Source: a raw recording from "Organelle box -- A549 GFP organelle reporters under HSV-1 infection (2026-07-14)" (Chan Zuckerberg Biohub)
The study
Live A549 human lung adenocarcinoma cells, each well carrying one of six GFP-tagged organelle markers, are left uninfected or given mCherry-tagged herpes simplex virus 1 (HSV-1) at MOI 3 and imaged every 3 h on a spinning-disk confocal.

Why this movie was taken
It is one field of many in a systematic collection, not chosen for what it shows. It is from infected well D4; the MAP1LC3B set has 32 infected fields (wells C4, D4) and 18 uninfected fields (A4, B4). Four panels show the same field: top left, GFP-MAP1LC3B (autophagosome marker), maximum projection that may not span the cells' whole depth; top right, label-free phase reconstructed from brightfield, one plane; bottom left, viral mCherry, which fills infected cells, one plane; bottom right, Hoechst (DNA), one plane. There are only 6 frames, at 0, 3, 6, 9, 12 and 15 h after virus addition; 0.351 µm per pixel. Contrast is fixed, with gamma 0.7 for fluorescence; the brightest parts can saturate. Bleaching, drift and focus are uncorrected. Cells can move, divide or detach unseen between frames.

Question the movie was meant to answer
Do the GFP-MAP1LC3B pattern, cell shape, nuclear DNA stain and viral mCherry signal change over 15 h after virus addition, and if so when and in which cells?

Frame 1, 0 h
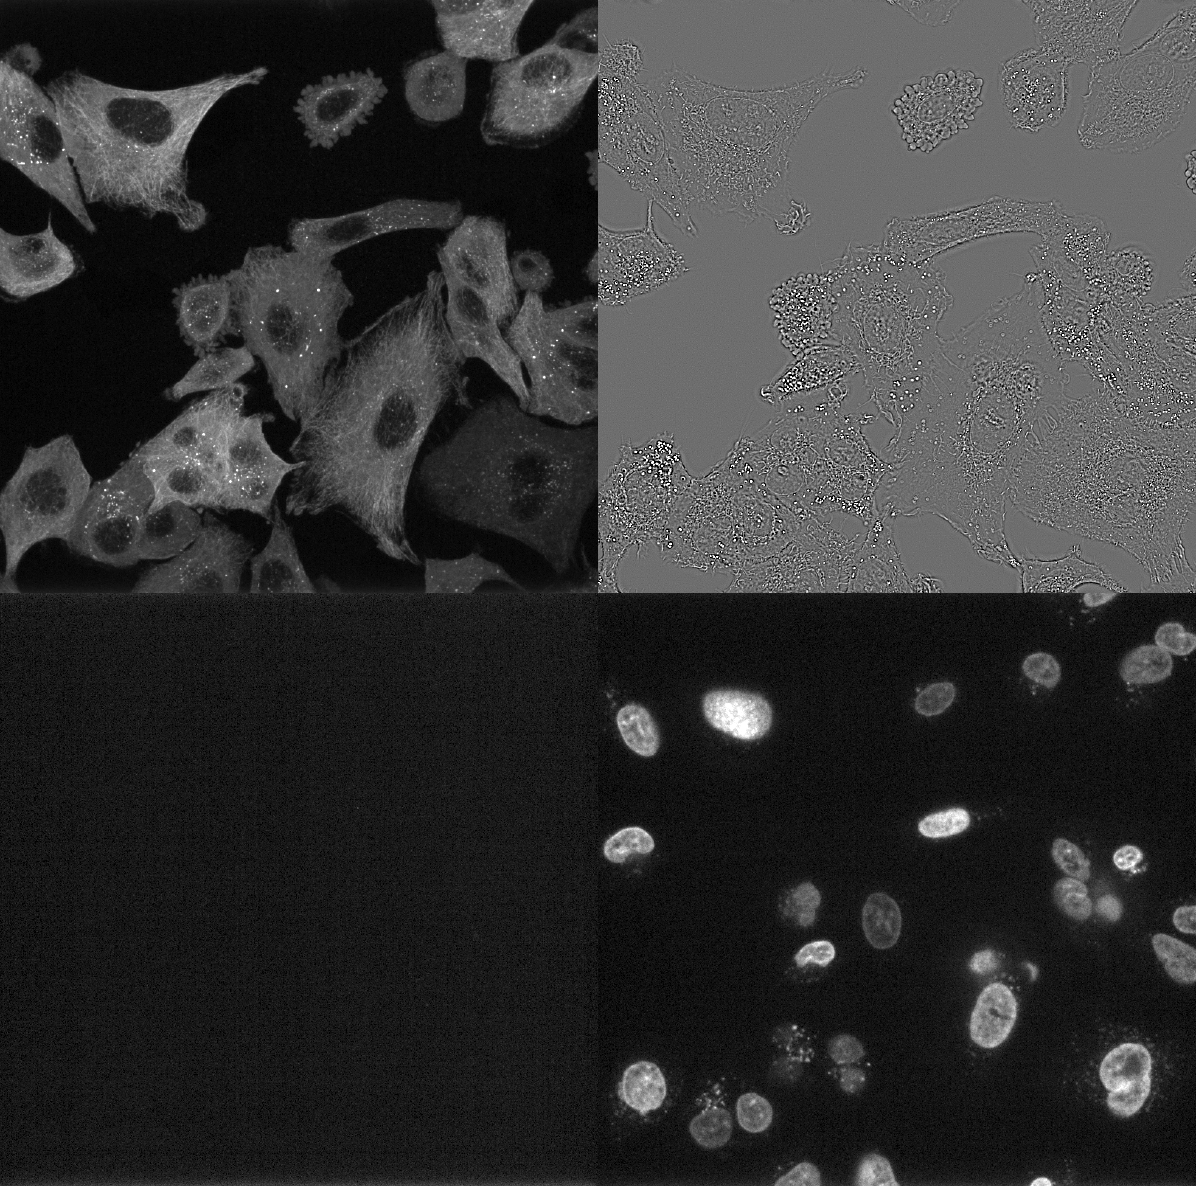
A549 cells are lung carcinoma epithelial cells, and here they carry GFP-MAP1LC3B, a readout of autophagy. LC3 exists as a soluble pool and as a lipid-linked form that sits on autophagosomes, which deliver cytoplasmic cargo to lysosomes. In other work, HSV-1 capsids travel along microtubules to the nucleus, where viral DNA is transcribed, replicated and packaged, and viral proteins such as ICP34.5 restrain autophagy by binding Beclin 1. The experiment asks whether infection shifts LC3 between these pools as cell and nucleus change.

At 0 h the cells show no detectable viral mCherry, as expected before viral genes have been expressed; this does not reveal which cells have taken up virus. Most cells are spread and attached, with LC3 throughout the cytoplasm and weaker in the nucleus. In several large cells it also follows fine fibres, probably microtubules, which LC3 can bind. Bright puncta, probably autophagosomes or autolysosomes, are numerous in some cells and sparse in others, so basal autophagy or reporter level already varies; number alone cannot separate faster formation from slower clearance. Most nuclei are smooth ovals with textured chromatin, though some are lobed or small and bright. A few small cells are already rounded with knobbly, blebbed edges, so that shape cannot by itself be credited to viral replication later.

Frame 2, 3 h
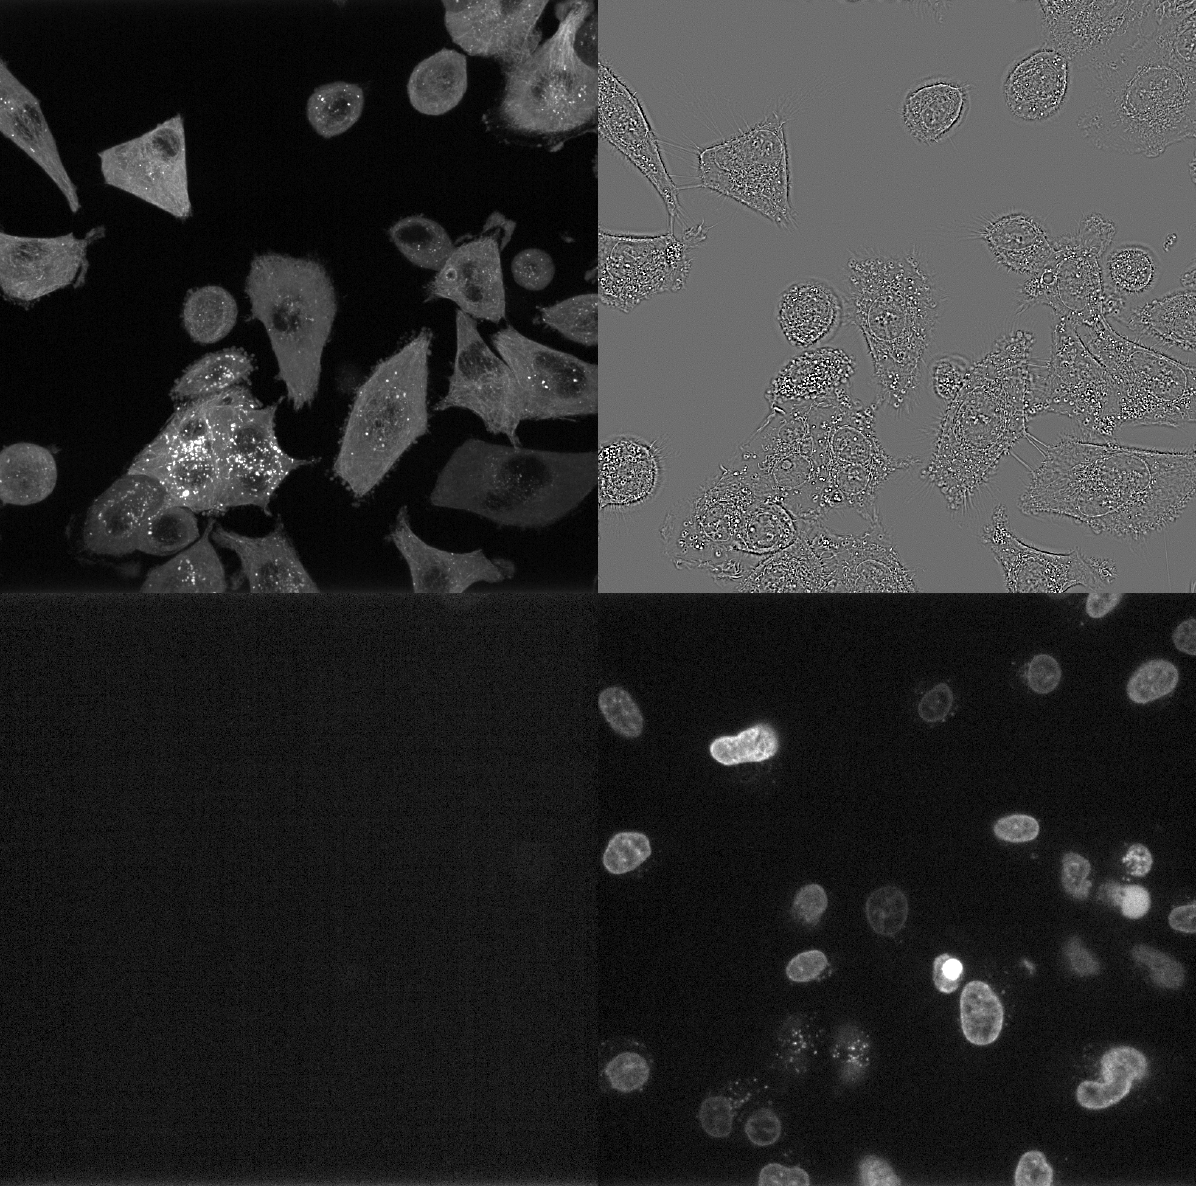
Most cells pull in and lose spread area before viral mCherry is clearly detectable. The large upper-left cell shrinks from roughly 2,400 to 800 µm², a compact triangle tethered by thin retraction fibres, and its nucleus becomes indented. The large fibrous cell right of centre also contracts and its LC3 fibres fade, probably because its cytoskeleton has reorganised. Uninfected fields spread over the same interval while infected ones contract, which favours an effect of infection over ordinary imaging stress if wells were handled alike. In other work viral ICP0 can dismantle microtubules (PMC2882321), but nothing here reports it. The small blebbed cells now have smooth edges, so their blebbing was reversible.

LC3 puncta nearly double in the lower-left cluster but remain sparse in most neighbours. Those cells are probably forming autophagosomes faster, clearing them more slowly, or attaching LC3 to damaged endosomes; virus entry is one possible trigger. Several nuclei, including those of the upper oval cell and a small lower-left cell, look dimmer and stain mainly at the rim. Uninfected nuclei do not, so early chromatin rearrangement is likely. The small rounded cell at the right is the first with mCherry, barely above background. Beside the fibrous cell, a small LC3-poor body with very bright, compact DNA, already present at 0 h, is probably a dying cell.

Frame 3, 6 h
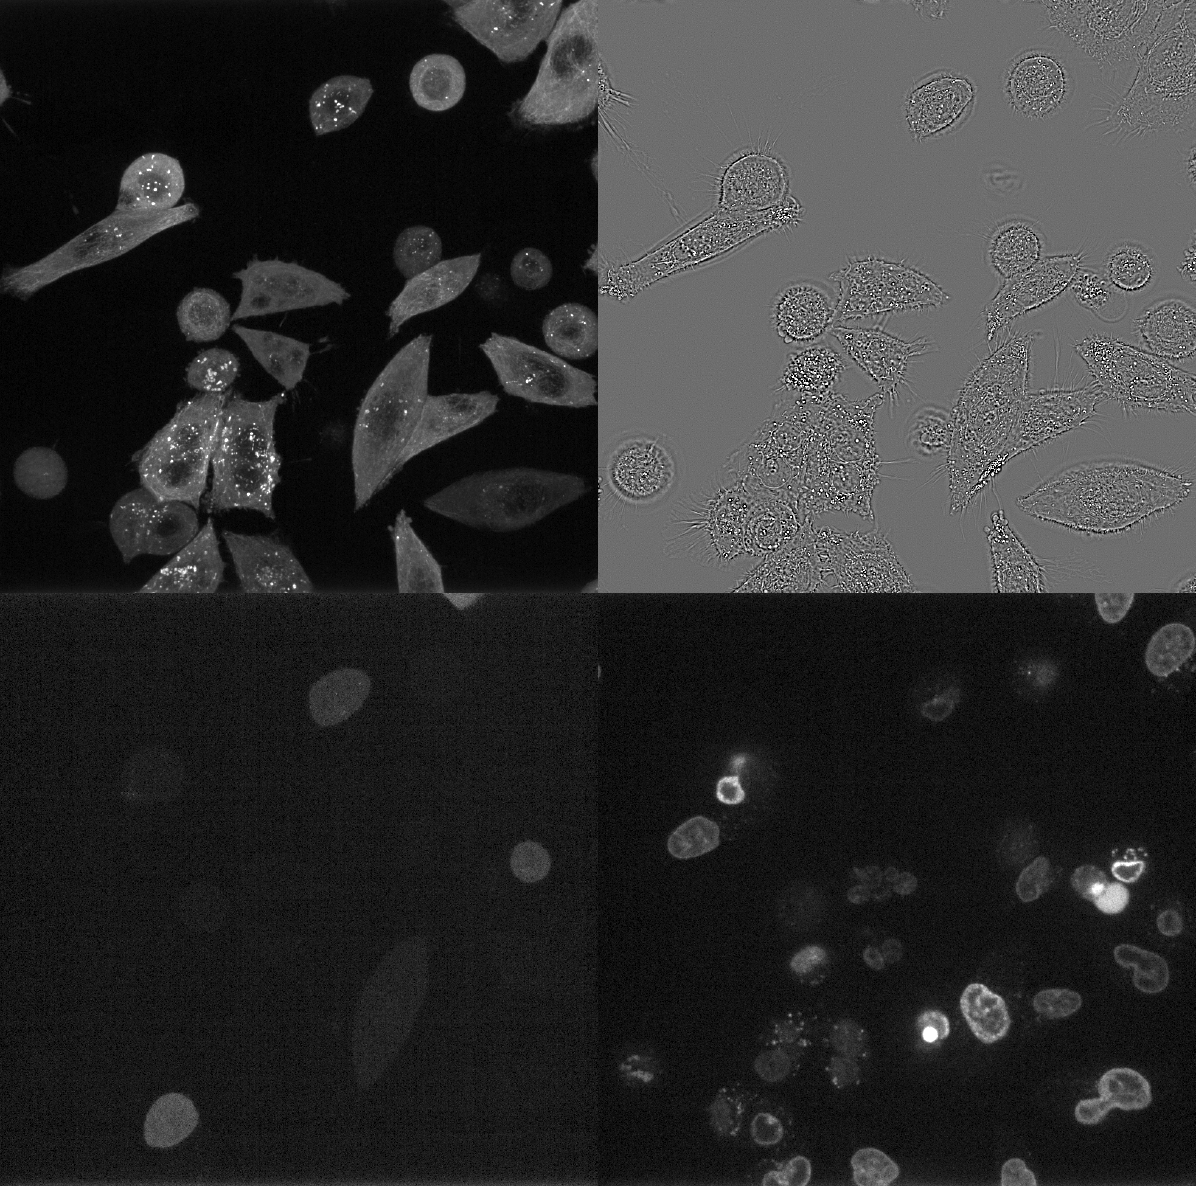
Viral gene expression has begun, unevenly, while cells keep contracting. mCherry is now clear in a few small cells: the rounded cell at the right, the upper oval cell and one in the lower-left group. It is fainter in the large, formerly fibrous cell and in two rounded ones, one of which is the upper-left cell, now shrunk to a ball with its larger LC3 puncta more conspicuous. Infected cells probably differ in dose or timing; a thick, rounded cell also reads brighter in one plane.

Host chromatin is moving outward. About a third of measurable nuclei now stain more strongly at the rim than inside, against none in uninfected fields. They include the right-hand spread cell, whose mCherry is barely detectable, so the change can precede clear reporter signal. In other HSV-1 work, growing replication compartments push chromatin outward (PMC6832731). The right-hand rounded cell has a collapsed, ring-like DNA mass.

LC3 does not track mCherry simply. The upper oval cell gained larger puncta as it turned positive, but the two puncta-rich lower-left cells stay mCherry-negative with fewer, more dispersed puncta, so puncta do not require detectable viral expression.

The cell just left of the formerly fibrous one probably divided unseen: two smaller cells, each with several small nuclear bodies, occupy its place, suggesting faulty chromosome segregation.

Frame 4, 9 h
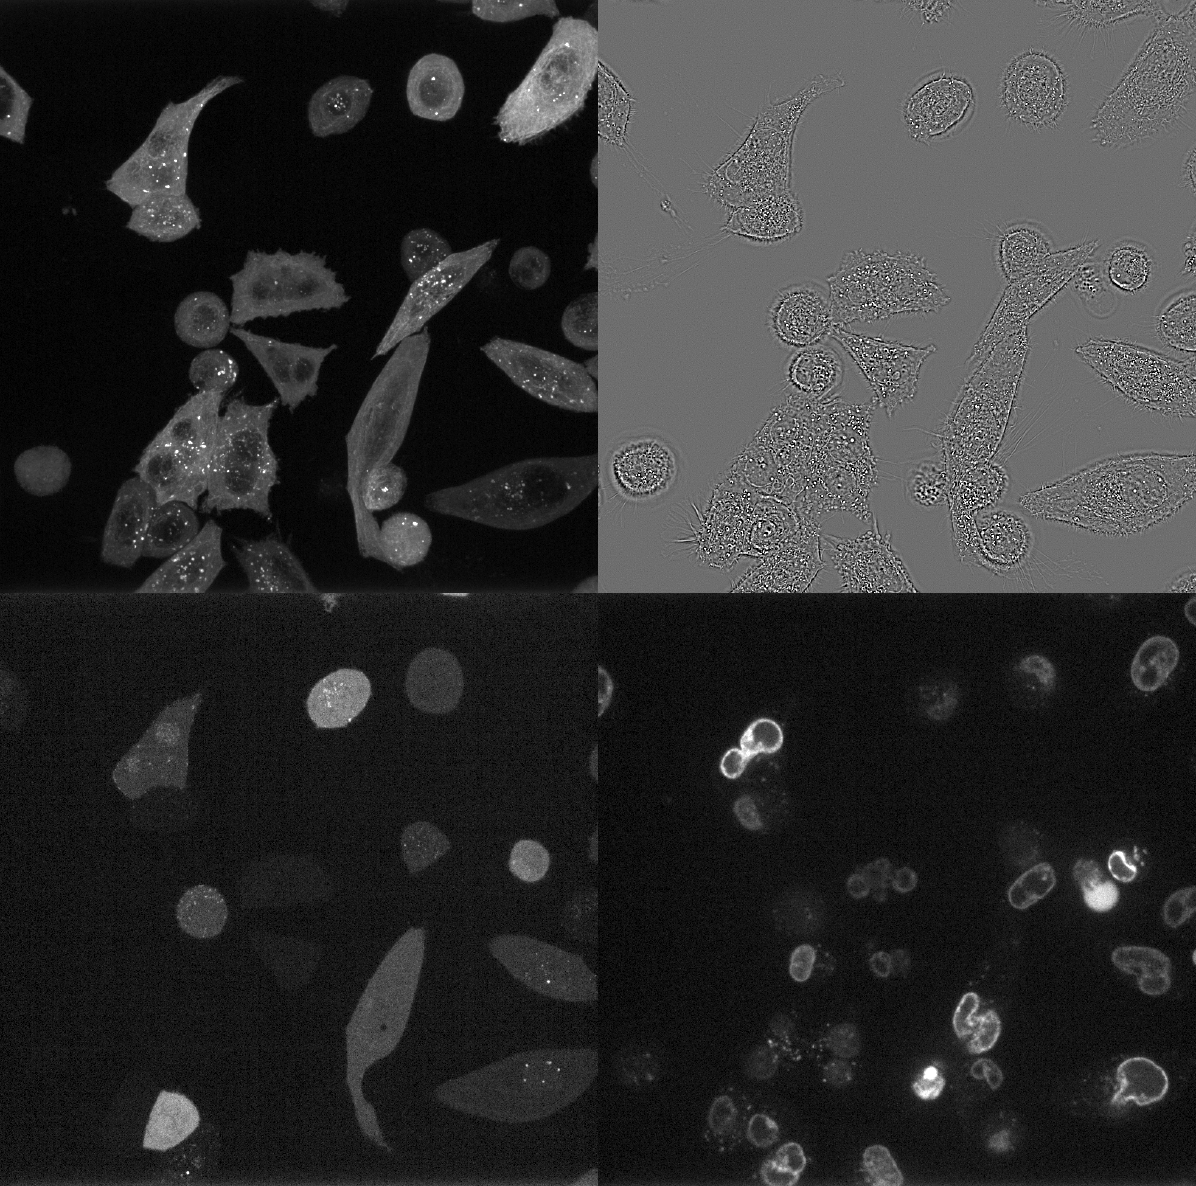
Viral gene expression is now accelerating and spreading across the field. The early mCherry-positive cells are brighter, and newly positive cells include the two right-hand spread cells, the upper round cell, the small cell by the mCherry-negative spindle and, faintly, the two central sister cells. They may have received less virus or started later; in other work onset varies by over 3 h between cells even at MOI 5, partly from events inside the nucleus (PMC5671993).

Chromatin hugs the nuclear rim around an enlarged, hollow interior in the lower right-hand cell and the upper-left cell. In the latter, mCherry is enriched inside both nuclear lobes, consistent with viral replication compartments displacing host DNA. In the lower right-hand cell, bright mCherry foci lie within or along that nucleus. The negative spindle cell's nucleus is becoming rim-stained too, so it may be infected without detectable reporter.

The upper-left positive cell, rounded at 6 h, appears to have re-spread while its spindle neighbour contracted, so rounding is not a terminal step here. Two rounded cells now press against the large central-right cell without detectable mCherry.

LC3 still diverges from mCherry: puncta increase in the lower right-hand positive cell but also in the negative spindle cell, while the large central-right positive cell loses most of its puncta. Viral restraint of autophagy could explain that loss, but variable basal turnover could too.

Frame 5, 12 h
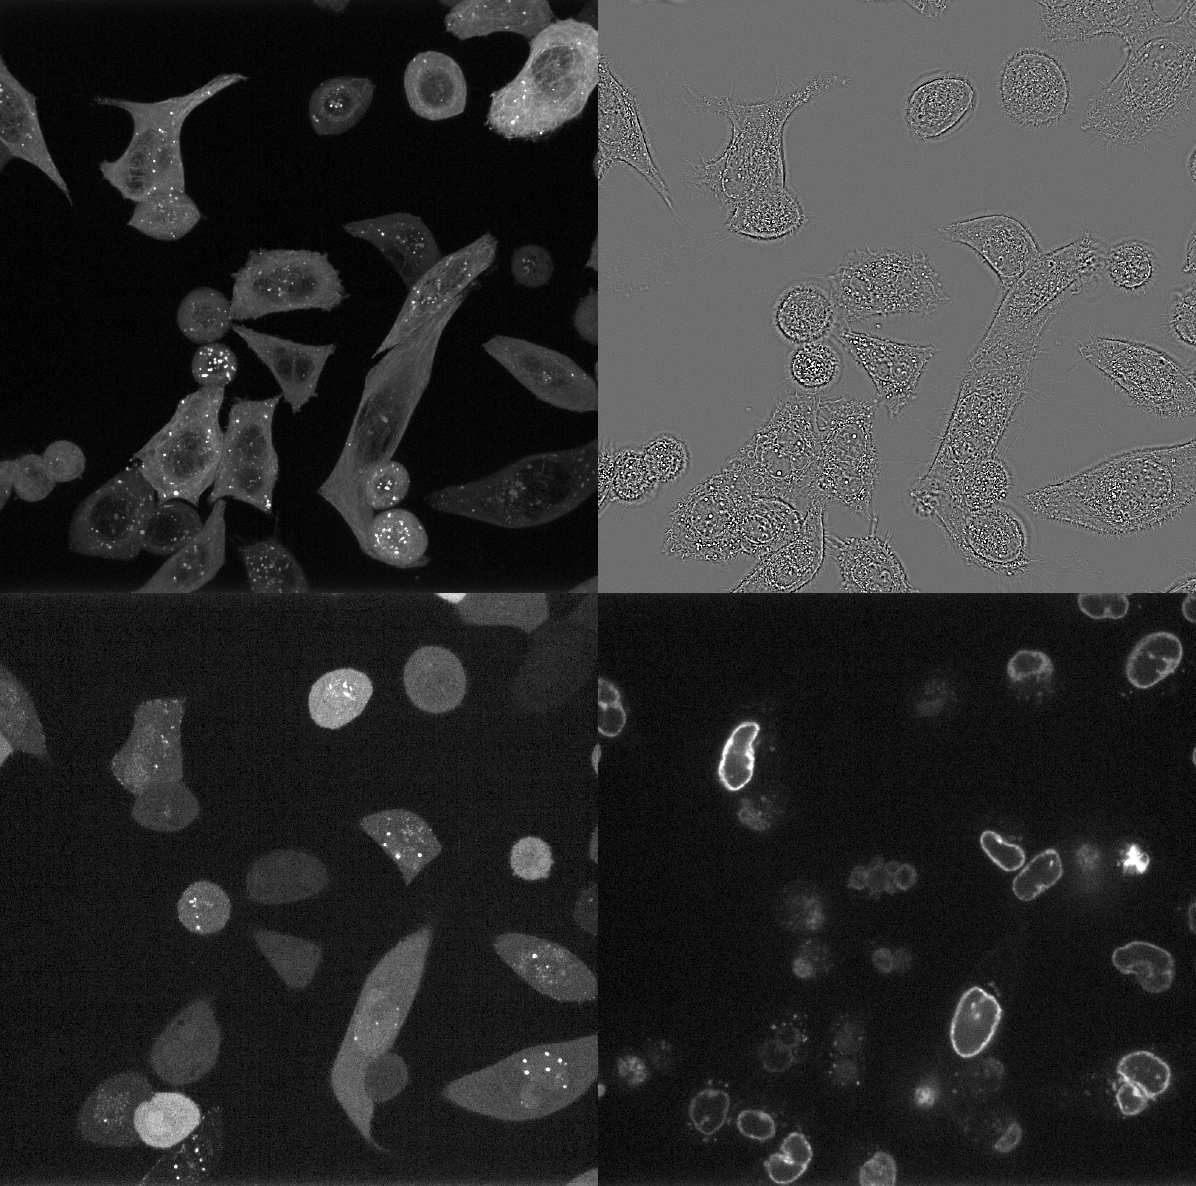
Viral expression now reaches most of the field: the two central sisters, the small cell under the upper-left one, the left lower-left cluster cell and the upper of the two rounded cells against the central-right cell are clearly mCherry-positive. Bright mCherry foci now stand out inside or along the edges of rim-stained nuclei in the lower right-hand, right-hand spread, crescent-shaped and bottom-edge cells. They are probably viral protein gathering at nuclear assembly sites or in aggregates, depending on what carries the tag. The upper-left cell also has foci in the cytoplasm beside its nucleus, where lysosomes or viral assembly membranes are possible.

Nuclei are being remodelled. The folded nucleus of the large central-right cell has become a smooth, rim-stained oval enriched in mCherry, and the upper-left cell's two lobes now appear as one elongated profile, consistent with swelling replication compartments. The mCherry-negative spindle cell's nucleus is also hollow and rim-stained, so absent mCherry does not prove a cell uninfected. The right-hand rounded cell's DNA ring has collapsed into a clump, probably death.

LC3 puncta fall sharply in the right-hand spread cell and modestly in the newly positive lower-left cell, but also in negative neighbours. They become much brighter in two rounded mCherry-negative cells, and more numerous in the rounded one that has just turned positive, suggesting stress or blocked clearance without a consistent tie to viral expression. A negative round cell at far left probably divided.

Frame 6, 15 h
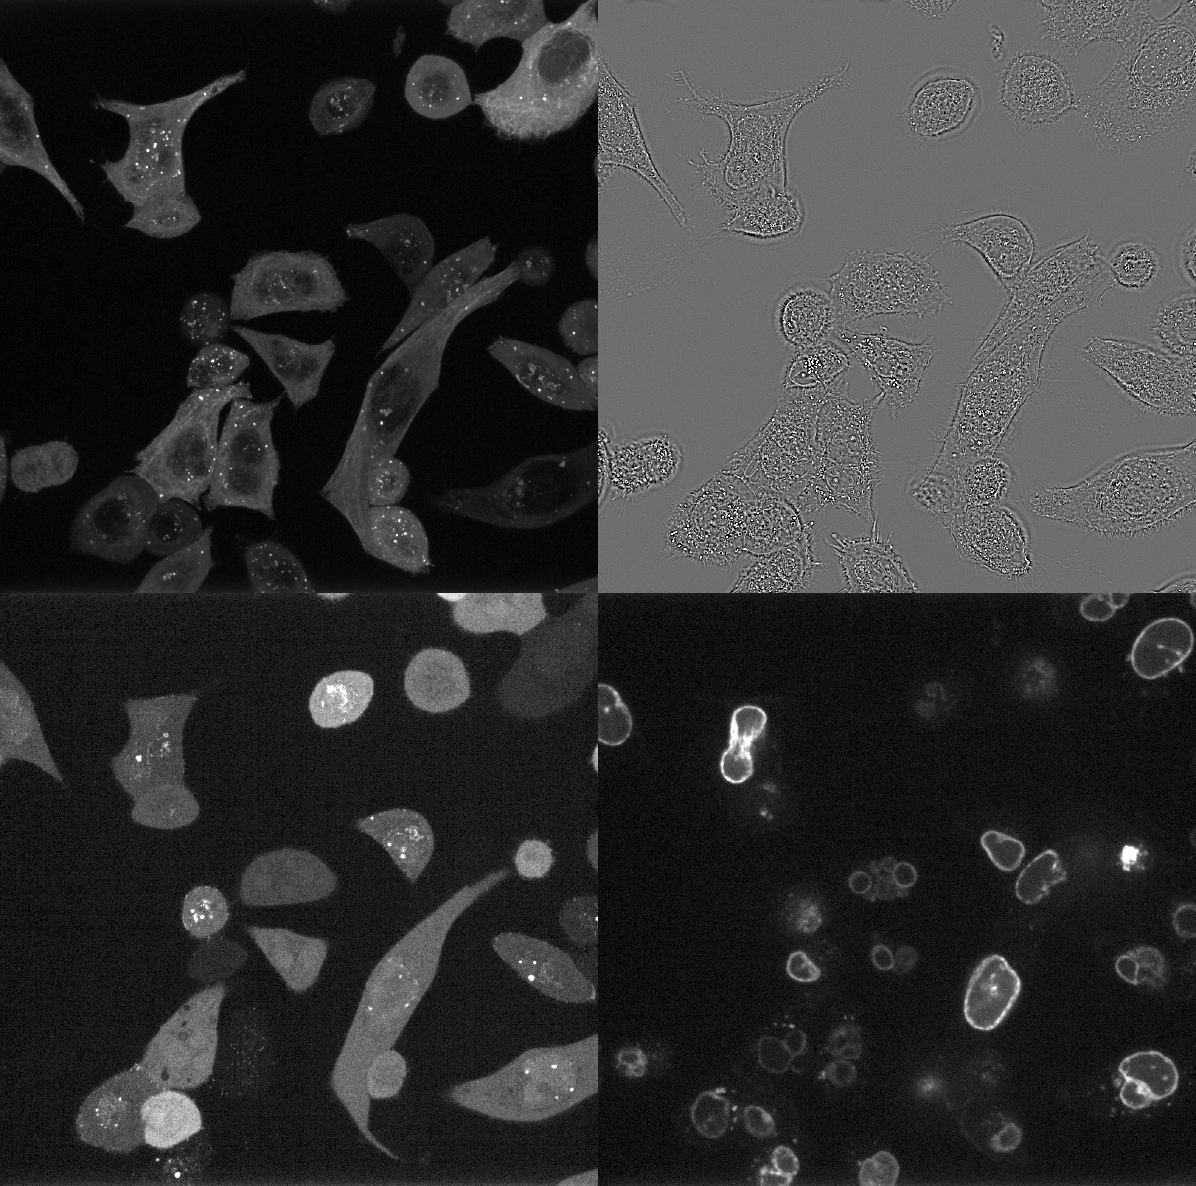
Infected cells are now deep in viral expression yet still attached and motile. mCherry roughly doubles in both central sisters, the left lower-left cell and the upper rounded cell beside the central-right one; in the lower-left cell it surrounds clear round vacuoles. That cell's puncta-bearing neighbour turns only faintly positive, mostly as fine speckles. The large central-right cell, its nucleus still rim-stained, extends a long process toward the collapsed right-hand cell, so expression has not disabled its cytoskeleton.

The two rounded cells with bright LC3 puncta lose their round shape and their puncta fade. One turns faintly mCherry-positive, the other does not, so that stress-like state was reversible and may reflect recovering turnover.

mCherry gathers in two places. Large foci remain inside the crescent-shaped cell's nucleus and one sits in the upper-left cell's lower nuclear lobe, pointing to nuclear viral protein rather than lysosomes. Smaller granules cluster beside the nucleus in both cells. In the upper-left cell LC3 puncta lie near these granules but mostly do not coincide with them, so autolysosomal uptake is unproven and viral assembly membranes remain possible. The upper oval cell's foci also cluster.

The upper-left nucleus is again two lobes joined by a waist, so its single profile at 12 h was not lasting fusion or smoothing. The far-left pair now forms one bilobed body, leaving its division uncertain.

